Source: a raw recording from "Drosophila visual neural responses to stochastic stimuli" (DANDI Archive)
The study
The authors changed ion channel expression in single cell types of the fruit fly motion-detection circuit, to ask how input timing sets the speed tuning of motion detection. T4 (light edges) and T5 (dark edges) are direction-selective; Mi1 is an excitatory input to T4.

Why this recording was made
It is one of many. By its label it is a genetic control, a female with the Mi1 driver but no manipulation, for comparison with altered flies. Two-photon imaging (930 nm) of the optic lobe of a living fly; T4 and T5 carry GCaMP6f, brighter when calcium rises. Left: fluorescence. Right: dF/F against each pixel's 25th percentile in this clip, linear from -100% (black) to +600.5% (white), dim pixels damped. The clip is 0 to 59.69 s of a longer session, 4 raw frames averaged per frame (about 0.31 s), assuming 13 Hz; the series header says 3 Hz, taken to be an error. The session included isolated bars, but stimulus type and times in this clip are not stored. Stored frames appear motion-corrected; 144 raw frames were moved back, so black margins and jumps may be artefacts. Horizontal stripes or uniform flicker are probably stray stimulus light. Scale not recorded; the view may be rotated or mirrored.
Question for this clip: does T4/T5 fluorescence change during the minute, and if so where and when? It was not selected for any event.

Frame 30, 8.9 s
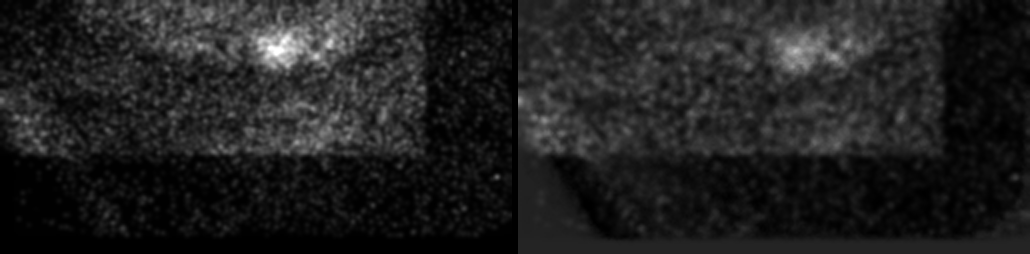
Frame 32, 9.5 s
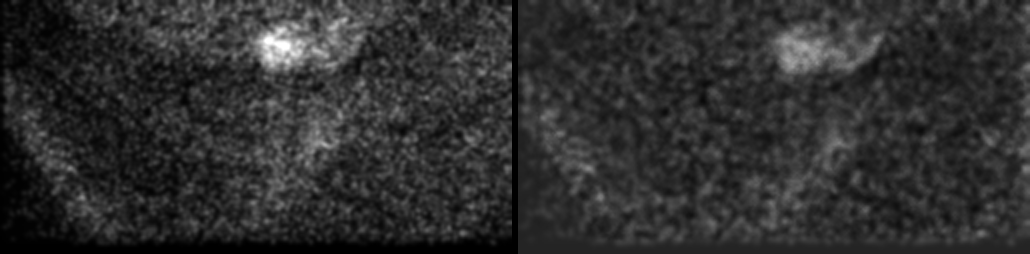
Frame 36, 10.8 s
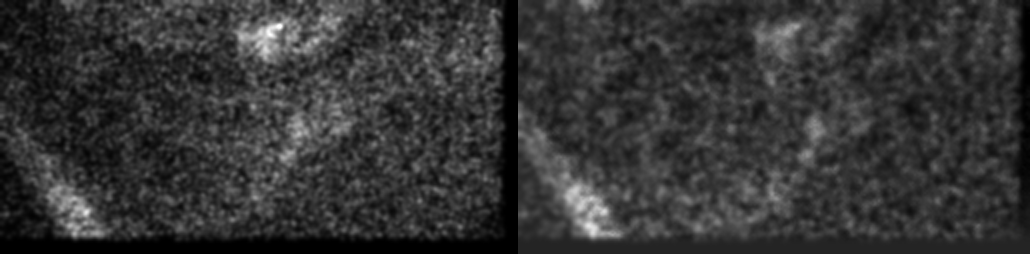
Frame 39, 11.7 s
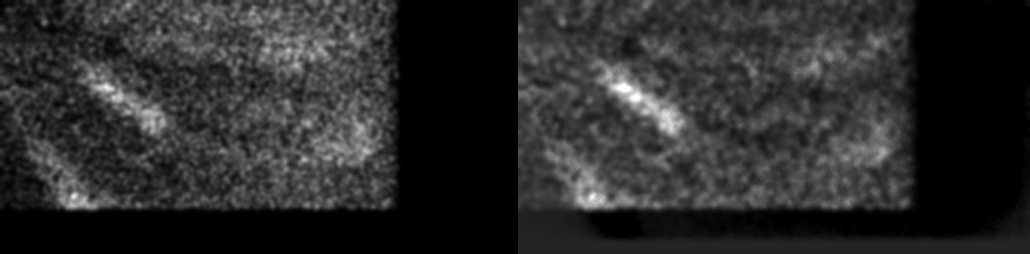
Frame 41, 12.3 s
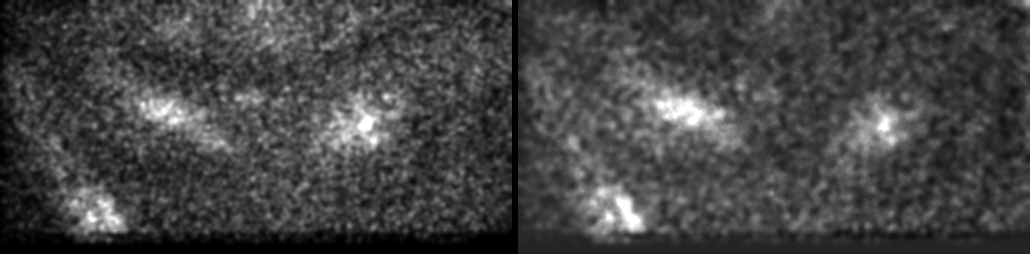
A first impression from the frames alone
The haze ramps and plateaus each last about 6 s, so it may serve as a built-in readout of edge position. Seen in the notes' timings: rises start near 9, 32.6 and 57 s; falls run about 21.5-27.5 and 44.5-50.5 s; a rise levels by about 38 s. This gives roughly equal ramps and holds in a cycle of about 24 s. Inference: a light edge slowly fills the display, then a dark edge clears it, and the leak follows the lit area. If so, the haze level at each site's peak would give its approximate receptive-field position without stimulus logs. A slow full-field luminance ramp would make the same haze but should not cause travelling activity so readily.

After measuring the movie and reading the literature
Screen light leaking into a fly-brain recording
A faint glow that rises and falls about every 24 seconds adds the same brightness to stained and unstained areas, so it is very probably light from the fly's display rather than brain activity; it marks roughly when the screen brightened and darkened, but in this recording it did not reveal where each cell looks.

First, what could not be tested: no stimulus log, raw frames or full-field control was available, and the source paper could not be opened. The direct test of the proposed readout, run in the main movie, came out against it.

T4 and T5 neurons signal moving light and dark edges, so a slow brightening could be calcium or the stimulus itself. Here it is not calcium. Dim and bright tissue gain 45.1 and 46.2 units, with slope 0.024 against baseline, and blocks outside the tissue gain 42-54. The same schedule is clear in 4 of 6 movies; one is weak and one is too displaced to measure. Stray display light is the likely cause, as the record suspects. In two of those movies slow activity is added to it (slopes 0.25-0.26).

The reader's times are roughly right: rises near 9, 32-33 and 57 s, falls near 20-27 and 44-51 s. Equal 6 s ramps and holds are not confirmed. Fitted ramps last 3.9-6.4 s, depending partly on the measure used, and holds 6.7-8.8 s. The excerpt contains only two and a half cycles. Fixed contrast means display scaling cannot produce the ramps; shifts cause brief dips.

What was on the screen is inferred. In 2 of 6 movies, local responses run in opposite order in the two rises. One is robust: rho -0.49 to -0.86, with or without haze subtraction. The other gives -0.48 to -0.70, but only after subtraction, and its two falls do not reverse. Moving edges that change direction would do this; a uniform ramp would not readily. The main movie and three others do not show it, and the main movie without subtraction gives +0.41. I put moving edges at about 75%.

The proposed use fails here. If direction changes, one haze level means different places. In the main movie, centre-right peaks at haze 0.96 then 0.31, while bottom-left stays at 0.71 and 0.74. Assuming opposed sweeps does not tidy the values (sum SD 0.42 against 0.38 shuffled). Within a steady ramp, haze also only restates elapsed time. Direction preference and calcium lag would add error (established knowledge).

The nearest paper opened, PMC9041195, treats stimulus-to-detector crosstalk as a nuisance to remove. Edges in four directions are a documented opening stimulus for T4/T5 recordings elsewhere (PMC13211874). What remains new is only the suggestion of using the leak as an epoch clock for unlogged archive data. This is an artefact with modest practical value.

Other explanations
1. Full-field luminance ramp, about 15-20%: explains haze and shared timing, and cannot be excluded in the main movie or in 4 of 6 movies; it does not readily explain reversed order in the two others.
2. A different patterned stimulus with a rising mean (for example bars accumulating, or edges along other axes), about 5-10%: not testable without logs.
3. Widespread calcium as the haze, about 2%: should scale with label and vanish off tissue; main slope 0.024 and off-tissue gain 42-54 oppose it. Counter-evidence: in other2 and other6 the increment does grow with base (slopes 0.26 and 0.25), so slow activity is added to the leak there.
4. Laser, detector or bleaching drift, about 1%: shared times in four flies oppose it.
5. Processing: fixed contrast, so display scaling cannot make the ramps. Motion-correction fill makes dips near 8.9, 26 and 34-35 s, and 4-frame averaging blurs ramp corners by about 0.3 s. The 0-60 s excerpt holds only two and a half cycles, so the period rests on two intervals.
6. Position by haze is only elapsed time: strong. In a monotonic ramp haze rank is time rank.

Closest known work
Nearest: PMC9041195 (opened in part). Same: crosstalk of stimulus light into two-photon detection, with spectral filters not always enough. Differs: it removes the leak by time-interleaving; the passages read do not use it as a clock.
PMC13211874 (opened in part): ON and OFF edges in four directions start T4/T5 recordings; DLP light is bandpass filtered and background is subtracted. Differs: another laboratory and rig; no leak readout in the passages read.
PMC4299654 (opened in part): receptive-field mapping in two-photon data from known stimuli.
PMC5582866 (abstract only): T4 responds to ON and T5 to OFF motion, four subtypes.
Left as new: only the idea of using the leak as a stimulus clock in unlogged archive data; not found in ten title-and-abstract searches.

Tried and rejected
Tests needed and not possible: comparison with logged edge speed and display width; raw 13 Hz frames; a known full-field-ramp control. Tests that went against the finding: equal 6 s ramps; same haze at each site across rises, and constant opposed-sweep sum, in main; response order in main, other2, other3 and other5 (none supports reversal). The other6 reversal disappears without haze subtraction, and its falls do not reverse. Other4's own haze was contaminated by activity near 12 and 35 s, so clocks from main and other6 were used instead. A check's finer blocks gave the same signs for other4 and other6 without a spatial null. Row-stripe test not diagnostic, since noise rose too. Several pairs, thresholds and clocks were tried; p values are uncorrected and the spatial-shift null is approximate. The closing lines of a check were cut off, so other6 was rerun; other5 with the other6 clock was not seen.

